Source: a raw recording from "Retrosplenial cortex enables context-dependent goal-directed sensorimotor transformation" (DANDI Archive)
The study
Thirsty head-fixed mice learn to lick for water after a brief whisker deflection, but only while one of two background noises plays; licking after a tone is always rewarded. The authors ask how context changes the flow of cortical activity from sensation to movement.

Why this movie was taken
It is one of many sessions combining widefield imaging with a laser spot aimed at one cortical site per trial, to excite inhibitory neurons (VGAT-ChR2 line, inferred) and so silence that site. Left dorsal cortex is seen through the skull; anterior right, lateral up, midline at bottom. One panel: jRGECO1a dF/F, brighter means more population calcium; single cells are not resolved. Blood volume also alters brightness (uncorrected), and the laser can cause a bright light artefact. Brown noise (whisker unrewarded) throughout. Four 5 s trials are joined, so the picture jumps at 5, 10 and 15 s. Whisker deflections: 1.0 and 11.0 s; no-stimulus trials: 6.0 and 16.0 s. Laser for 1 s from each time: first three at a control site just off the left edge, last at x 72%, y 31%. No lick responses; other movements unlisted. 0.1 s per frame (5 raw averaged); pixels 27.8 µm.

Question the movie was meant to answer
Does cortical signal change around whisker, no-stimulus and laser events in this context, where and when?

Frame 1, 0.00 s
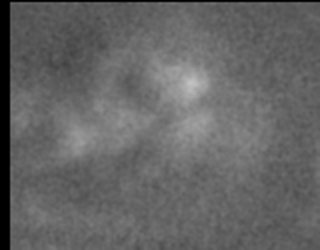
The dorsal cortex of this awake mouse is already active one second before the whisker deflection, in a patchy pattern. jRGECO1a reports pooled calcium, combining spiking and synaptically driven activity from many neurons. The strongest signal is a compact lateral focus beside the approximate tongue/jaw sensory area, so probably orofacial sensory cortex, with a weaker patch just medial to it and another in posterior, probably visual, cortex. The whisker barrel field, just behind the orofacial focus, is only moderately active, and the dimmest territory is farther posterolateral, near auditory cortex.

In other work, whisker input reaches the barrel field through brainstem and thalamus within tens of milliseconds, giving focal responses in primary and secondary whisker somatosensory cortex before frontal areas join (PMC8285666). Tongue-jaw motor areas are strongly engaged when the mouse licks. Brown noise means whisker deflection earns no water here, so the question is how far the sensory volley travels when no lick follows. The laser is meant to drive inhibitory neurons and silence local excitatory cells; its first three targets lie outside the imaged cortex, as controls.

Neither stimulus nor laser has begun, so these foci reflect ongoing activity, perhaps from small movements or posture, with some possible blood-volume contribution. One frame cannot separate these, but later responses must be judged against this uneven baseline.

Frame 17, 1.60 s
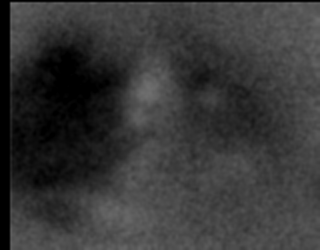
Barrel cortex is the brightest lateral site in the frame of the first whisker deflection, but cortex was already surging beforehand, so a sensory response cannot be isolated. At 0.80 s a strong focus flares between the barrel field and tongue/jaw cortex while a posterior band brightens, probably from spontaneous network activity or an unlisted movement. That flare is fading by 0.90 s. Barrel cortex rises instead, through 2.8% at 0.90 s to 4.0% at 1.00 s, then falls to half by 1.10 s. Because the rise began before deflection, a small whisker volley may be added to a moving burst. Whisker motor cortex gains only about 1%, within a broad medial rise, so there is no strong frontal spread.

Auditory and posterolateral cortex sink from 1.10 s, while a visual band stays active to 1.40 s and a tongue/jaw focus is active at 1.30–1.40 s. By 1.60 s most posterior cortex has dropped well below its starting level, sparing a mid-lateral strip. Synchronous withdrawal of excitation after a burst is a plausible cause; so fast a fall favours calcium over blood volume. The control laser, on since 1.0 s beyond the posterior edge, could recruit inhibition through scattered light or be seen by the mouse, and one trial cannot separate these causes.

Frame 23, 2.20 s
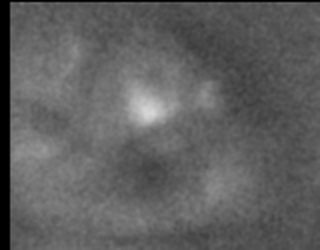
Excitation returns to orofacial sensory cortex before posterior cortex recovers. The tongue/jaw focus that was active until 1.50 s, and lost in the wide trough at 1.60 s, fires again at 1.70 s as a compact spot. By 1.90–2.00 s the activity forms a curved band reaching back toward the barrel field. By 2.20 s the strongest activity is at the posterior end, just in front of and medial to barrel cortex, while the tongue/jaw site has weakened. This could be a wave through local connections or sequential recruitment of linked facial areas. Because the same site was already active 0.3 s after deflection, this is a resumption rather than a new late event; it is too slow for the first whisker volley, and an unlisted orofacial movement or spontaneous activity is more likely.

Posterior cortex flickers between trough and partial recovery, dimming at 1.60, 1.80 and 2.00 s with a rebound at 1.70 s, and it regains activity by 2.20 s. The trough is most persistent near auditory cortex. Release from laser-related inhibition fits the recovery, just after the laser ends at 2.0 s, but the rebound with the laser on argues against steady silencing. Awake mouse visual cortex can generate bouts near 5 Hz by itself (PMC12894671), and swings this rapid are too fast for blood volume alone.

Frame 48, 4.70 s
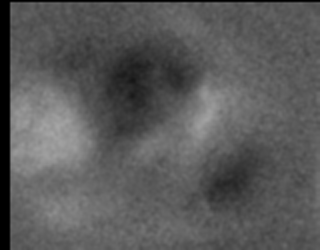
With no stimulus or laser acting, cortex first surges along the midline, then keeps switching between distinct coactive patterns, as expected when internal state and movement drive it. At 2.40–2.50 s, retrosplenial and neighbouring medial cortex brighten together to nearly 4%, with whisker motor cortex joining, while cortex-wide signal more than doubles. An arousal change or body movement is a good candidate. By 2.60 s activity has shifted to a broad medial territory that was depressed at 2.20 s, and by 3.00 s most of the cortex is quiet. Lateral sensory cortex and a separate posterior patch, probably visual cortex, are active together at 3.40 s. The patch is gone at 3.90 s, leaving a mid-lateral focus, and both regions are active again at 4.30 s.

By 4.70 s the posterior patch stays active while barrel cortex with its neighbours, and an anteromedial site near whisker motor cortex, fall well below their surroundings. An oblique active strip between them lies over tongue/jaw sensory cortex. This probably reflects withdrawn excitation or local inhibition; a fall within 0.2–0.3 s is fast for blood volume alone. Because the laser ended at 2.0 s, depressions clearly arise without it, although these lie in sensorimotor rather than posterior cortex and so do not test the earlier posterior dimming.

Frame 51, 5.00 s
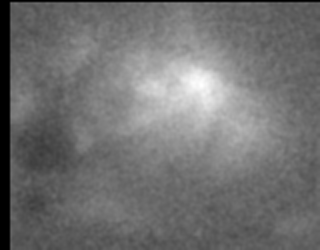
In the last moments of the first trial, lateral sensorimotor cortex keeps changing state while posterior cortex stays active. A mid-lateral population that was depressed at 4.70 s becomes active as a compact focus at 4.80 s, then largely fades by 4.90 s. Meanwhile the depressed territory shifts medially and anteriorly, replacing the oblique active strip. The posterior patch, probably visual cortex, holds its activity and its sharp anterior border throughout, so the two regions are not tied to one common rise and fall. Local recurrent excitation and inhibition, or small movements, could drive the lateral switching.

The 5.00 s pattern belongs to a new trial, so the apparent flare is not a response or a continuation. This trial starts with strong activity across mid-lateral cortex, spreading more weakly anteriorly, and a dim posterior patch. With the no-stimulus time and control laser still 1 s away, this is again ongoing activity, and it resembles the mid-lateral activity that opened the first trial.

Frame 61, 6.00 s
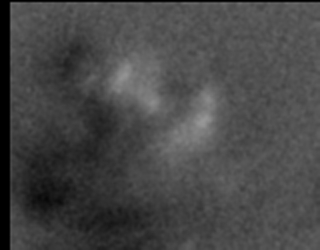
Before this trial's no-stimulus time, orofacial sensorimotor cortex concentrates its activity while posterior cortex plunges and then fires one brief burst, all without whisker deflection or laser. From 5.00 to 5.50 s the lateral population narrows into a curved band whose peak moves medially onto tongue/jaw sensory cortex, and cortex just behind it falls quiet. Local excitation passing along the band with inhibition following is a plausible cause; a small orofacial movement could also drive it.

Posterior cortex, probably visual areas, sinks to a deep, widespread depression at 5.60 s, then flips within 0.1 s to broad activity at 5.70 s as the sensorimotor band weakens. Most of this burst has gone by 5.80 s, when a focus behind the band, close to the whisker sensory areas, is strong instead. By 6.00 s posterior and medial cortex are depressed again, leaving two weaker active patches, near barrel and tongue/jaw cortex.

The trough at 5.60 s precedes the listed laser onset by 0.4 s, so a deep posterior depression needs no stray light. A posterior rhythm alternating between down-phase and rebound could explain the sequence, and the earlier dimming during the first laser may partly share this origin.

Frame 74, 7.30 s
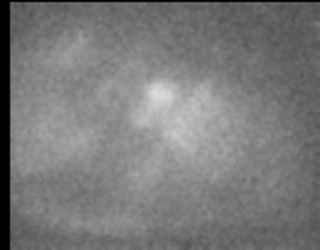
Cortex drops into its widest depression so far within 0.1–0.2 s of control-laser onset, and a lateral population then flickers on and off without whisker deflection. At 6.10 s almost all of posterior and lateral cortex, including barrel cortex, is dark. A focus between the barrel field and tongue/jaw cortex returns at 6.20 s, dims at 6.30 s and fires strongly at 6.40 s, amid dark posterior and anterolateral surroundings. Recurrent excitation with surrounding inhibition could produce this alternation; a self-generated whisker or facial movement could also drive it. Frames 0.1 s apart are too coarse to fix its rhythm.

Posterior cortex partly recovers at 6.50 s, after the focus has collapsed, then stays deeply depressed from 6.60 to 6.80 s, probably across visual areas. The trough retreats toward the posterior edge by 6.90 s and is gone at 7.10 s. At 7.30 s calcium signal is raised across most cortex, strongest in a compact mid-lateral site and a broader territory anteromedial to it, perhaps reflecting arousal or rebound, with possible blood-volume contribution.

A posterior depression again deepens during the control laser and clears near its end, so inhibition by stray light, or a visual reaction to the flash, remains possible. Yet cortex was already dimming before onset, and the brief recoveries argue against steady silencing.

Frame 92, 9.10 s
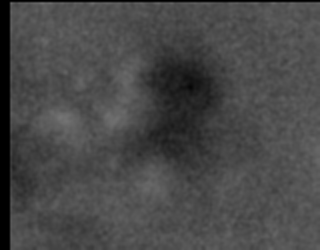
Sensorimotor cortex fires its strongest and widest burst so far without a whisker deflection, then the same territory sinks below its surroundings. At 7.40–7.50 s an oblique band flares from tongue/jaw sensory cortex back to posteromedial sensory cortex while most of the cortex brightens, including barrel and whisker motor cortex. The band probably spans orofacial, limb and trunk representations, so an unlisted body movement is a good candidate. The control laser ended 0.4–0.5 s earlier, which rules out direct laser light, though not rebound excitation.

The signal declines smoothly and the burst has collapsed by 7.90 s. Activity then persists in tongue/jaw and neighbouring lateral cortex at 8.20 s and builds in a posterior patch, probably visual cortex, by 8.50–8.80 s. By then a depression traces much of the former band, and by 9.10 s it has deepened laterally while its posteromedial end partly recovers.

Inhibition or lost excitation could explain this, but a trough 1.3–1.6 s after the peak of so large a burst also fits increased blood volume absorbing light.

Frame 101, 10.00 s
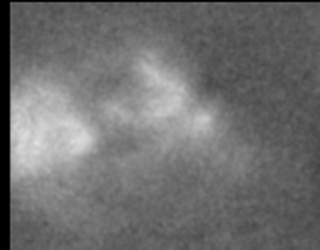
Posterior cortex recovers and stays active to the end of this trial, while orofacial and other lateral sensorimotor cortex alternates between depression and brief bursts. Between 9.20 and 9.40 s activity rises across posterior and medial territory, probably including visual and retrosplenial areas. The depressed zone shifts forward into an oblique anterolateral strip, with a small active focus just behind it. At 9.70 s a broader lateral population flares and nearly erases the depression, yet by 9.80 s it has collapsed and the depression is back, while the posterior patch persists. No stimulus or laser is acting, so local excitation and inhibition or small movements are likely drivers.

Increased blood volume could still underlie the lasting depression, but it cannot easily produce this 0.1 s reversal, which points to neurons. jRGECO1a can fall by half in about 0.11–0.18 s in Thy1 transgenic mice (PMC6181368), although this mouse's expression is unknown, so a sudden end to firing could account for much of the drop.

The 10.00 s pattern opens a new trial: strong posterior activity and an oblique lateral band are its baseline, 1 s before whisker deflection.

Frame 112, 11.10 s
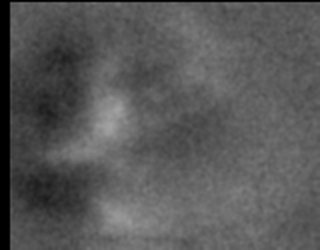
Barrel cortex brightens in the frame of whisker deflection, and posterior cortex then drops from strong activity to depression. Beforehand, probable visual areas stay active and peak near 10.40–10.50 s, as a curved band along the midline, probably retrosplenial cortex, joins them. An anterolateral band stands out by 10.70 s with a trough behind it. This broad recruitment before any stimulus suggests a change in arousal or a movement.

At 11.00 s a focus at the barrel field rises from 0.5 to 2.8%, and it is still clear at 11.10 s. This timing and place fit a whisker response. The anterolateral band near tongue/jaw cortex brightens in the same frame and has faded by 11.10 s, so a coincident burst or movement cannot be excluded. Whisker motor cortex barely changes, so any volley gains little access to frontal areas.

Most posterior activity survives at 10.90 s and some at 11.00 s, but by 11.10 s it has sunk in two zones flanking an active strip that leads to barrel cortex. This is the closest match yet to laser onset, so inhibition by stray light, or a visual reaction to it, deserves weight. The spared strip and earlier decline also allow a spontaneous down-phase.

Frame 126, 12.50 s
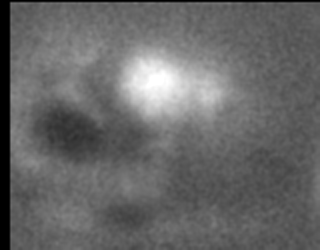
Orofacial sensory cortex builds a strong late activation after this deflection, while posterior cortex is deeply depressed. The barrel focus is gone by 11.30 s, within 0.3 s of deflection. At 11.30 s a compact focus appears instead at tongue/jaw sensory cortex, with a weaker patch between it and the barrel field. By 11.80 s the focus is strong and activity spreads into tongue/jaw motor cortex, more like recurrent recruitment or an unlisted mouth movement than the first whisker volley. No lick was recorded.

Posterior cortex rebounds at 11.20 s, then its depression is most extensive at 11.60–11.90 s. It flickers at 12.00–12.10 s and is largely replaced by activity at 12.30 s. Posterior dips have now accompanied all three control lasers, which favours a link to the laser, through stray-light inhibition or the sight of the flash. They could equally follow the trial's timing, which is the same each time, and the 11.20 s rebound argues against steady silencing.

Sensorimotor cortex itself falls below its surroundings at 12.30 s. A large population between the barrel field and tongue/jaw cortex then fires from 12.40 to 12.50 s, with a weaker anterior partner. Rebound or self-generated facial movement could drive this; it is too late for the initial sensory volley.

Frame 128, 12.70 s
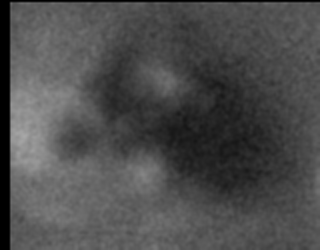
Lateral sensorimotor cortex loses its burst within 0.1 s, and a broad depression then takes over much of central and anterior cortex, probably including tongue/jaw and anterolateral motor areas. At 12.60 s only a faint remnant of the large population survives, and its anterior partner is gone. The depression is first clear anteromedial to the burst, then by 12.70 s deepens and spreads back and laterally around the remnant. Because it does not start where firing was strongest, simple exhaustion of the active cells fits poorly; surround inhibition or lost shared excitatory drive is more likely. The collapse is too quick for blood volume alone and implies that firing stopped abruptly, at about the limit of jRGECO1a's decay.

Posterior cortex moves the other way: its trough shrinks, the far posterior edge becomes more active, and a small medial focus appears behind the new depression.

The control laser ended at 12.0 s, so deep, widespread depressions do not require it. This one lies in sensorimotor cortex, however, so it does not settle the cause of the posterior dips.

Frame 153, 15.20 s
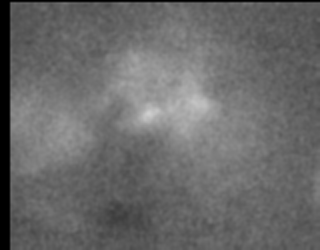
Sensorimotor cortex swings through deep troughs and a strong spontaneous barrel burst well after stimulus and laser have ended. At 12.90 s nearly all sensorimotor cortex, including barrel and motor areas, goes dark while the posterior edge stays active. It rebounds at 13.00 s, and by 13.10 s activity forms a band along the midline, probably retrosplenial, with a wedge reaching into central cortex. This has faded by 13.50 s, leaving a narrow lateral trough that is patchy at 14.00 s. Visual cortex dips briefly at 14.20 s.

By 14.40 s central and anterior cortex are deeply depressed. At 14.70–14.80 s the trough is very dark and central, while a lateral focus and the posterior edge are active. At 14.90 s barrel cortex and its surroundings flare to about 6%, one of the movie's strongest bursts, with no deflection in the preceding 3.9 s. Inhibition around this population, or lost excitatory drive followed by its return, is plausible; self-generated whisking could also supply the input. Neither laser inhibition nor an imposed whisker stimulus is required.

The 15.20 s pattern belongs to a new trial. Lateral sensorimotor and posterior cortex are active, and the upcoming anterolateral laser target sits just ahead of the strongest lateral activity, at an intermediate level.

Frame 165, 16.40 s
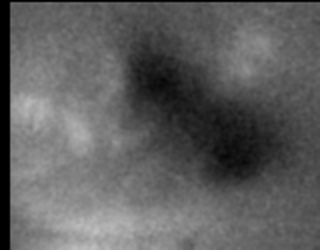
Tongue/jaw and anterolateral motor cortex fall into a deep depression after the laser starts at 16.0 s, beside the targeted site. Orofacial cortex fires strongly until 15.9 s and is fading in the 16.0 s frame. Anterolateral and tongue/jaw motor cortex are already below their surroundings at 16.1 s. At 16.2 s a mid-lateral focus and a midline posterior band, probably retrosplenial, are active. By 16.4 s the depression runs obliquely from mid-lateral sensory cortex through the tongue/jaw areas to anterolateral motor cortex, engulfing that focus. Whisker motor cortex is spared.

A steady bright patch appears just beyond the target as the laser comes on. Blue light photoswitches jRGECO1a (PMC4846379), so this is laser light rather than firing, and it hides what happens to cells at the target. The trough beside it may reflect direct inhibition beyond the patch or lost excitation from the target to connected areas; a spontaneous down-phase remains possible, since the decline overlaps the end of a burst.

Posterior cortex becomes more active this time, unlike during the control lasers, so the posterior response may depend on laser position. Yet a posteromedial depression appears at 15.6 s with no laser and clears by 16.0 s, so one trial cannot establish cause.

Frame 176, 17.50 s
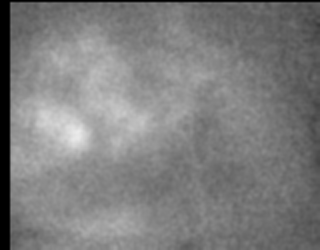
Tongue/jaw sensory and motor cortex reach their deepest depression under the anterolateral laser, then recover in sequence rather than all at once. The trough is darkest and widest at 16.6 s. Its anterolateral motor end begins to refill by 16.7–16.8 s, with the laser still on, while the mid-lateral part persists as a shrinking remnant at 17.1 s and is almost gone at 17.3 s. The tongue/jaw areas stay below −1.2% for 0.5 s, from 16.4 to 16.8 s, whereas their earlier troughs at that depth lasted only 0.1–0.2 s. This persistence makes silencing the best candidate: inhibitory neurons driven at the target could suppress neighbours and withdraw excitation, with local circuits partly escaping before laser offset. A chance down-phase is still possible in a single trial.

The bright patch beside the target holds its place to 17.0 s and is lost after the laser ends, as expected of laser light, so silencing at the target itself cannot be judged.

Posterior cortex, probably visual, stays active and strengthens, joined by a neighbouring anterior focus that spreads toward barrel cortex by 17.5 s. The probable retrosplenial band weakens after 17.1 s, so recovery is not simply a cortex-wide brightening.

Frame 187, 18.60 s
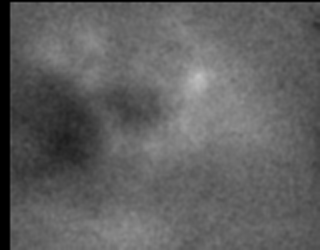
Posterior cortex switches from sustained activity to a moderate depression that sweeps laterally across it, more than a second after the laser ended. The probable visual patch and its anterior neighbour fade gradually from 17.6 to 18.0 s, leaving modest activity at 18.2 s. By 18.4 s a trough occupies posteromedial cortex while a lateral visual focus survives. By 18.6 s the trough has engulfed that focus, the medial side has partly recovered, and a second trough lies just in front, near barrel cortex. This probably reflects a travelling down-phase, with excitation withdrawn from linked areas in turn. Blood volume may deepen troughs where cells were active a second earlier, but the medial start and rapid shift argue against it alone.

Orofacial sensory cortex, just behind the laser target, instead concentrates activity into a compact focus, perhaps with a small movement, so this is not cortex-wide dimming.

Posterior dips therefore arise without laser light, but this one is shallower, about −1.5% at its darkest, and briefer than the long trough of 11.6–12.1 s. It weakens a laser explanation for the control trials without replacing it.

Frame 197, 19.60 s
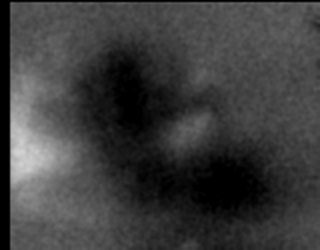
Posterior cortex, probably visual, reactivates as much of sensorimotor cortex falls into one of the movie's deepest depressions. The earlier troughs have nearly filled by 18.8 s. Posterior activity appears by 19.0–19.1 s and is strongest near the posterior edge at 19.5–19.6 s. A lateral pair of foci near orofacial cortex fires from 19.1 to 19.4 s while a trough grows behind and medial to it, over barrel cortex, so surround inhibition could contribute at first. By 19.6 s the pair has faded and the depression curves from barrel and secondary whisker cortex to whisker and anterolateral motor cortex. A small oblique active strip lies just medial to tongue/jaw sensory cortex, suggesting local re-excitation.

The probable retrosplenial band dips at 18.9–19.0 and 19.4–19.5 s, so these regions follow different rhythms. Loss of shared excitation across the whisker sensorimotor network is plausible; the deepening within 0.1 s is too fast for blood volume alone.

The laser ended 2.6 s earlier, so equally deep troughs arise without it. This one, however, centres on whisker areas and deepens abruptly, whereas the trough under the laser was centred on tongue/jaw cortex and was sustained, so it is only a partial counterexample.

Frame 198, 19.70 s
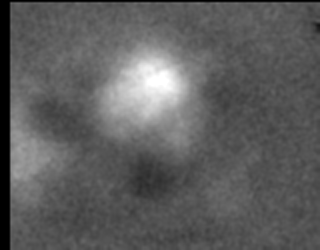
Lateral cortex including the barrel field flips within 0.1 s from deep depression to one of its strongest bursts, with no whisker deflection in this trial. The active population covers much of the depression's posterolateral arm and peaks just anterior to its darkest part at 19.6 s, between barrel and tongue/jaw cortex. A weaker tail reaches the former oblique active strip, so that small active site may have helped recruit its neighbours. A shared return of thalamic or cortical excitation, or self-generated whisking, could also drive this.

The anterior and medial trough, over whisker and anterolateral motor cortex, refills at the same time but does not fire strongly, leaving a shallower remnant medial to the burst. Posterior cortex, probably visual, weakens but stays active, so this is not uniform brightening. jRGECO1a can rise this quickly and blood volume cannot.

The laser ended 2.7 s earlier, so direct release from silencing is unlikely. Barrel cortex jumps by about 5% here, more than twice its rise in the 11.0 s deflection frame, so timing rather than size is what favours a sensory contribution there.

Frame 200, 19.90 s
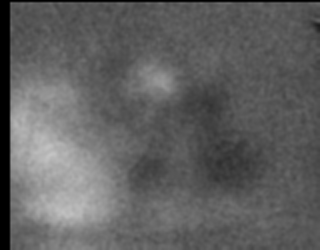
Posterior cortex, probably visual, swings from modest activity through a deep two-lobed depression at 19.80 s to broad activation by 19.90 s, while the lateral burst decays on a separate course. The burst remains strong at 19.80 s and shrinks to a weak focus around its former peak by 19.90 s, so this is not a uniform change in brightness. A brief posterior down-phase followed by rebound, or a shared return of thalamic drive, is plausible. Visual cortex of awake mice produces spontaneous bouts near 5 Hz (PMC12894671), and this down-up swing has about that tempo, although frames 0.1 s apart cannot define a rhythm. Blood volume cannot reverse so fast, and so local a swing fits calcium better than brain movement.

Anterior motor cortex instead forms a new trough by 19.90 s, beside a small persistent one just behind it. Lost excitation as the lateral burst collapses could contribute.

The laser ended 2.8 s earlier and this trial has no deflection, so an abrupt posterior fall, like the one at 11.10 s, does not by itself indicate laser silencing.

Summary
The dorsal cortex of this awake mouse kept switching among regional activity patterns; pooled jRGECO1a signal rose and fell within tenths of a second. Populations probably excite neighbours and linked areas, while inhibition or lost shared drive quiets them. A strong burst between barrel and tongue/jaw cortex preceded the first deflection (0.8 s). Barrel cortex brightened in the frame of each deflection (1.0 and 11.0 s), with little change in whisker motor cortex. Midline cortex surged at 2.4 s, and without any deflection an oblique band from tongue/jaw to posteromedial sensory cortex fired at 7.4–7.5 s. Posterior, probably visual, cortex dipped and flickered during all three control lasers. Orofacial cortex fired late after the second deflection (11.8 s) and a neighbouring lateral population at 12.5 s. During the anterolateral laser, tongue/jaw and anterolateral motor cortex stayed depressed (16.4–16.8 s), recovering by 17.3 s while visual cortex strengthened. Barrel cortex and its surroundings also burst spontaneously at 14.9 and 19.7 s. Such swings suggest internal state or unlisted movement dominated, with some blood-volume contribution.

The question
Partly. Barrel cortex rose to 4.0% at 1.0 s and from 0.5 to 2.8% at 11.0 s, but not at the no-stimulus times, which suggests a modest, brief whisker response with little frontal spread and no lick. The first rise began before deflection, the second coincided with a lateral burst, and comparable spontaneous rises occurred, so two trials cannot prove it. Later foci (11.3–12.5 s) lay mainly in or near orofacial cortex. Posterior dips accompanied all control lasers (1.6–2.0, 6.1–6.8, 11.6–12.1 s), but a deep dip at 5.6 s preceded one, and the same mouse shows a long posterior dip in another session without laser. Stray-light inhibition is therefore possible, not required. The tongue/jaw depression under the anterolateral laser outlasted every other one there (0.5 s against 0.2 s or less), the best sign of silencing. The bright patch by the target followed the laser and is light, so the target itself cannot be read. Averaged trials, laser-free deflections and rewarded-context trials are needed.

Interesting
1. Barrel cortex brightened at deflection while whisker motor cortex hardly changed. In another, rewarded session from this mouse, where licks followed, whisker motor cortex rose clearly. Context may limit the spread, but licking itself could explain it. Confidence is low. Test: compare averaged non-lick deflections across both contexts.

2. Posterior depressions recurred in similar places (6.1 and 11.6–11.9 s), with brief rebounds. They could be bouts like the roughly 5 Hz activity known in mouse visual and retrosplenial cortex (PMC12894671), a reaction to seeing the laser, anticipation or light-driven inhibition. Confidence is low. Test: faster imaging, silicon probes, and laser-off or opsin-negative trials with jittered timing.

3. Several reversals took 0.1 s (5.6–5.7, 9.7–9.8, 19.8–19.9 s). A calcium-insensitive tdTomato recording from another mouse showed much smaller 0.1 s changes, so most of this is probably neuronal; the trough 1.3–1.6 s after the 7.5 s burst still suits blood volume. Confidence is moderate. Test: haemodynamic correction, calcium-independent fluorescence and motion tracking in the same mouse.

